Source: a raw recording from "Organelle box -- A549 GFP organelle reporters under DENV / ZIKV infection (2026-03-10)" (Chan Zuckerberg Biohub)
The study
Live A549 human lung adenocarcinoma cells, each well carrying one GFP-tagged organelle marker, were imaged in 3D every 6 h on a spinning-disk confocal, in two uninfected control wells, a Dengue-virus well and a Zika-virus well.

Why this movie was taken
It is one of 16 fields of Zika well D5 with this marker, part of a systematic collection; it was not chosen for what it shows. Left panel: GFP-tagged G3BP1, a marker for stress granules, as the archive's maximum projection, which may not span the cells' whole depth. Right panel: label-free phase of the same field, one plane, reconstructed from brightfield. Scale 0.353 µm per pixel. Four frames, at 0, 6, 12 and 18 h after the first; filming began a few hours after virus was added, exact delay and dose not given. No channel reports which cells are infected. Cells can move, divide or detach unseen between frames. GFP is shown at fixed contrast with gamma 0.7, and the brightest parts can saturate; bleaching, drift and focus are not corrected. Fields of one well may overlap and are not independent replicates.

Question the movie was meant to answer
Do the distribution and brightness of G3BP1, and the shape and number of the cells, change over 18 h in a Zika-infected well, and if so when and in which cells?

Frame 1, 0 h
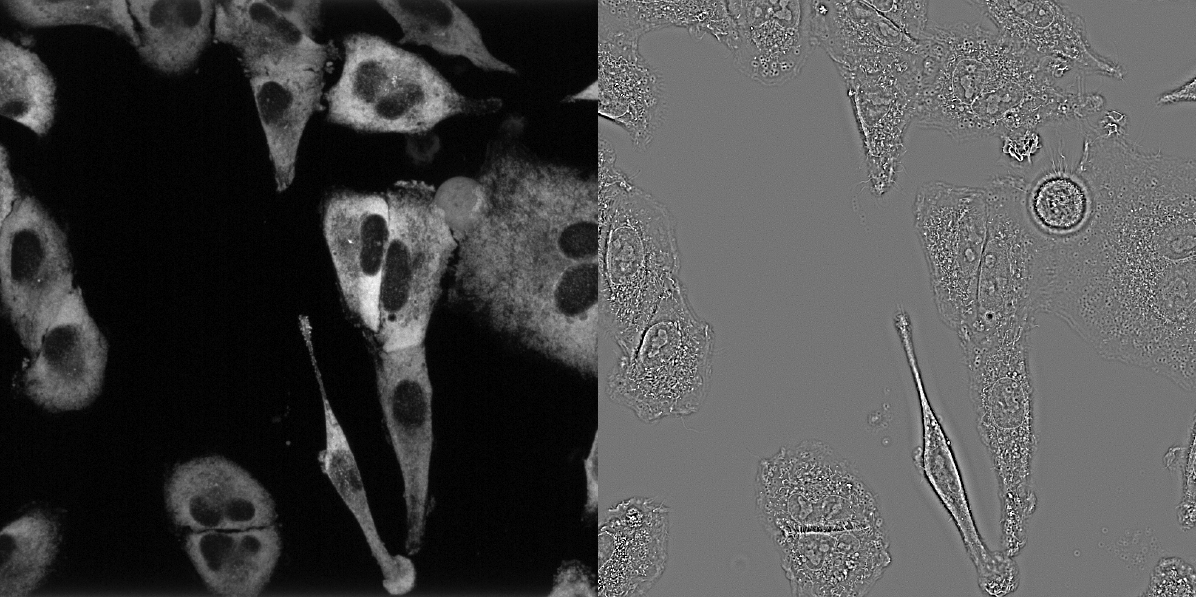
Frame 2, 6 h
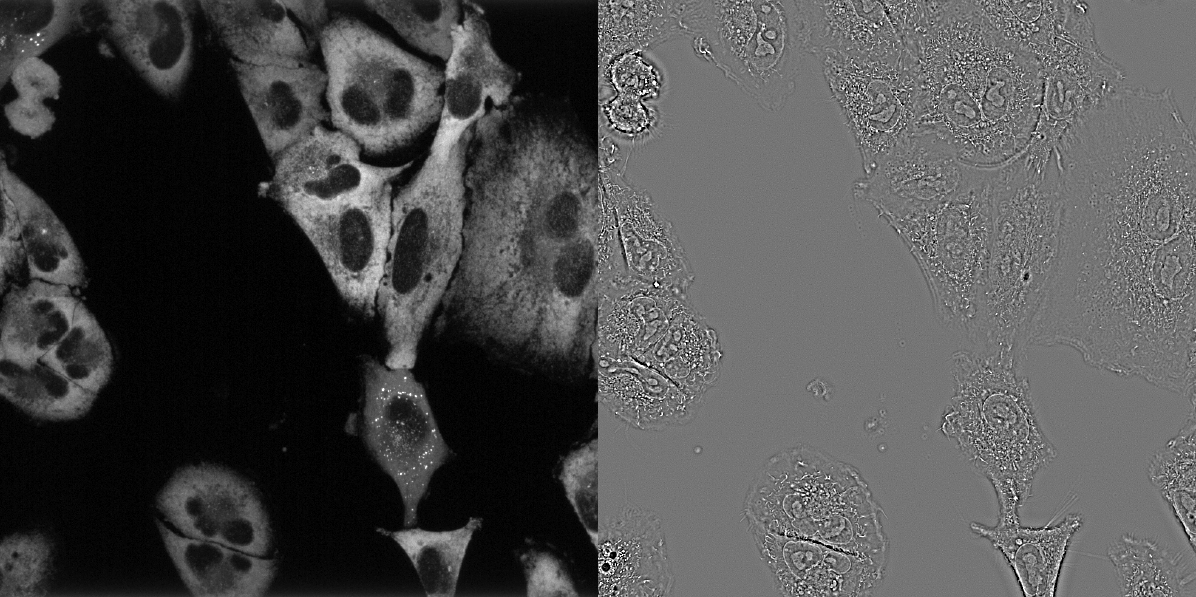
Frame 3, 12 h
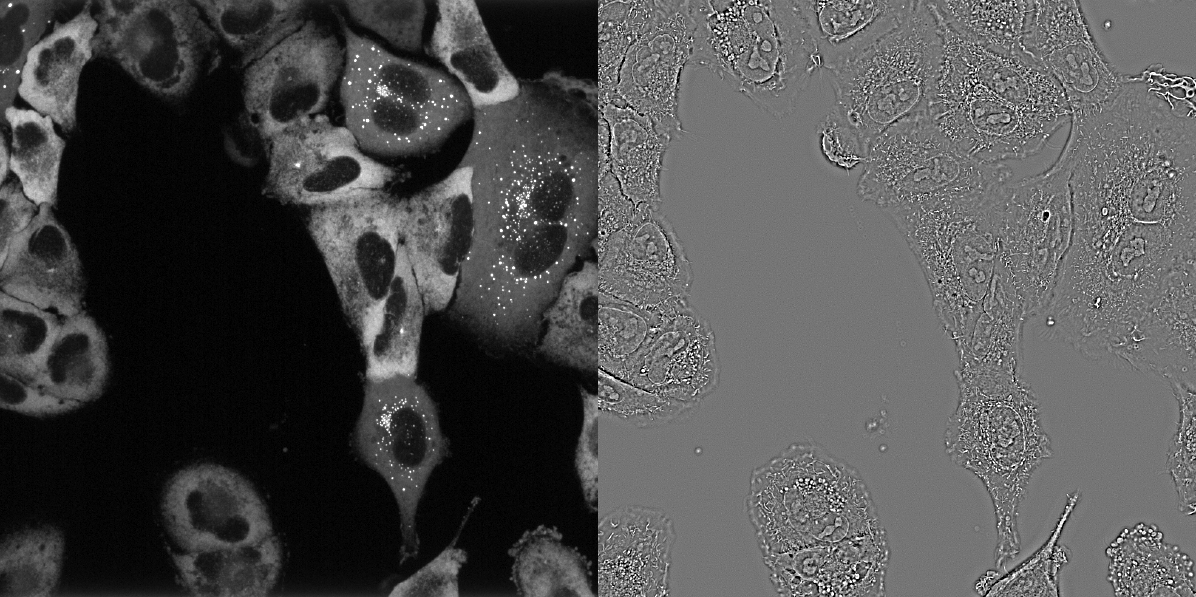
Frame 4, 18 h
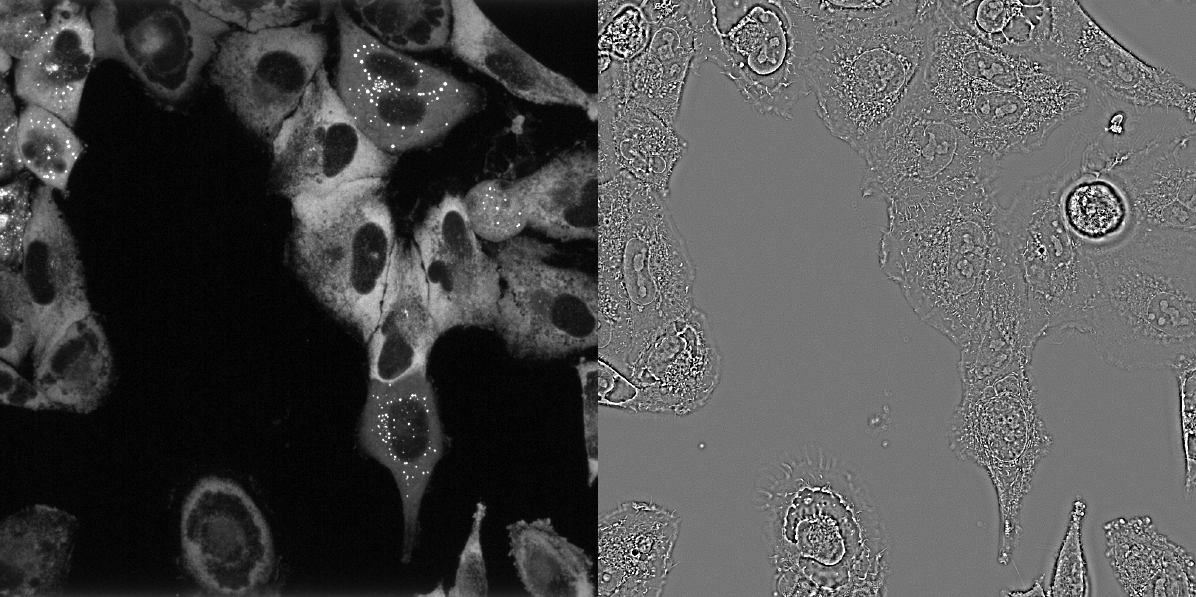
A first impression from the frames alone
G3BP1 granules and large vacuoles occur in different cells. The frames show G3BP1 condensing into many puncta in some cells, while other cells open large G3BP1-free hollows and keep their remaining G3BP1 smooth. No clearly vacuolated cell in this field carries a scattered granule response. In other work Zika swells ER into vacuoles and often suppresses stress granules. The two states could therefore be advanced infection (vacuoles, granules blocked) and early infection or an uninfected bystander (granules). That reading is inference, because infection is unmarked and only a handful of cells are involved.

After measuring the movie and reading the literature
Granules and big vacuoles seldom share a cell
In four fields of a Zika-virus well at 18 hours, none of 8 cells with large empty spaces clearly showed the scattered G3BP1 granules seen in 27 other cells, but with so few cells, and some borderline ones, this may still be chance.

The tests that would settle this were not possible: infection is unmarked, dengue fields were not opened, and scoring was by hand, not blind, in 4 of the well's 16 fields, which are not independent replicates.

What is seen is two striking cell states at 12-18 h. Some cells gather G3BP1 into many small granules. Others open large G3BP1-free spaces round the nucleus, which phase shows as sharp-edged compartments beside a separate nuclear outline. At 18 h in the main field, 0 of 4 scored vacuolated cells carried scattered granules, while 5 other cells did. That count alone is compatible with chance (p=0.28).

Across four Zika fields I scored 8 vacuolated, 27 granule-bearing and 37 other cells. By eye 0 of 8 vacuolated cells were clear doubles, against 2.8 expected (stratified p=0.021). One double raises p to 0.14. The detector gave nonzero contrast-normalised counts in 3 of 8 vacuolated cells; most calls lay on rims or neighbours, but several lay in the textured cytoplasm of one cell. Borderline cells exist, above all a ZIKV_15 cell with granules and many dark compartments at 12 h that had rounded by 18 h. Maximum projection could also fill hollows in granule cells and so produce part of the separation.

Granules appeared in 4 of 4 Zika fields and scored vacuoles in 3 of 4; neither was seen in 2 uninfected fields. Spot density rose in every Zika field, though ZIKV_1 began high (122 to 178), and fell in controls.

The first reader's stages, early or bystander granules and advanced vacuoles, remain untested. Two granule cells kept granules 6-12 h without vacuoles, and two vacuolated cells showed no granules earlier. This mildly favours alternative responses, but six-hour gaps and four cells cannot exclude a sequence. Nuclear indentation does not identify infection: one granule cell clearly had it beforehand, three in the main field had oval nuclei, and controls show it too.

The nearest paper opened, PMC10830107, reports stress granules in about 10% of Zika-infected A549 cells and smaller, rounder RNase L-dependent bodies in wild-type A549 given dsRNA. PMC7008361 describes those bodies live, and PMC8177694 shows that not every dengue-infected A549 cell activates RNase L. The granules here are about 0.8 µm, near the resolution limit, with segmented eccentricity 0.71-0.79, so neither identity is secure. Zika vacuoles are also in print (PMC7697661, opening only).

What is left as new is only the per-cell comparison. I favour alternative responses at about 40%, with chance close behind at 30%. Blind scoring of all fields, then staining for NS3, dsRNA, phospho-eIF2alpha and GAPDH mRNA, would decide it.

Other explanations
(a) Chance non-overlap of two minority states: about 30%. For: MAIN p=0.28; pooled p fails with one double. Against: 0 of 8.
(b) First reader's reading (vacuoles = advanced infection with granules blocked; granules = early infection or uninfected bystander): about 15%. For: ZIKV inhibits SGs in most infected cells (PMC6613768). Against: two granule cells persist 6-12 h unvacuolated; the ZIKV_15 granule cell rounds up next, so granules are not always early; published SGs occur in infected cells (PMC10830107). Bystander version untested, and oval nuclei of MAIN granule cells do not oppose it.
(c) Imaging or scoring artefact: about 15%. Maximum projection can fill hollows with signal from above or below, hiding vacuoles in granule cells, and lobed nuclei can be confused with vacuoles. V cytoplasm is dimmer (median 0.105 vs 0.191, p=0.014), so small granules might be missed by a fixed threshold; against that, ZIKV_15 granule cells as dim as 0.08-0.12 gave 9-26 spots.

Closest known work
Nearest, PMC10830107 (opened, passages): A549, ZIKV 24 h; about 10% of ZIKV-infected cells contain SGs, nearly all SG-containing infected cells phospho-eIF2alpha positive; with dsRNA, wild-type A549 make smaller, more spherical RNase L bodies, generally mutually exclusive with SGs. Same: cell line, virus, G3BP1, cell-to-cell variation. Differs: fixed cells; no vacuoles in passages read. Left as new: only the per-cell comparison of granules with vacuoles, in 72 cells.
PMC7008361 (opened, passages): small spherical G3BP1 bodies after dsRNA, live in U-2 OS and A549; no vacuole comparison in passages read.
PMC8177694 (opened, passages): most but not all dengue-infected A549 cells activate RNase L. No vacuoles in passages read.
PMC6613768 (opened, passages): ZIKV inhibits arsenite SGs; about 20% of infected cells still form them.
PMC7697661 (opening only): vacuoles in ZIKV-infected neural progenitors. PMC5225315, PMC7508361 (openings only): translation repression; ZIKV infection of muscle cells. PMC8435300, PMC7708840 (openings only): ZIKV ER rearrangement.

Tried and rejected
Cytoplasmic texture does not separate G from N (p=0.17); dark-area fraction does not separate V from N (p=0.59), so vacuoles could not be scored automatically. Diffuse G3BP1 fell in two tracked granule cells (0.22 to 0.15; 0.41 to 0.20) but small hand ROIs, bleaching and thickness make it unusable; one ROI missed its cell. Raw spot counts reach 42 in a bright textured N cell, so a local-contrast rule was added. Indented nuclei as a sign of infection: rejected, inconsistent among granule cells and present in controls. DENV_7 could not be opened. ROIs cover most, not all, cells.

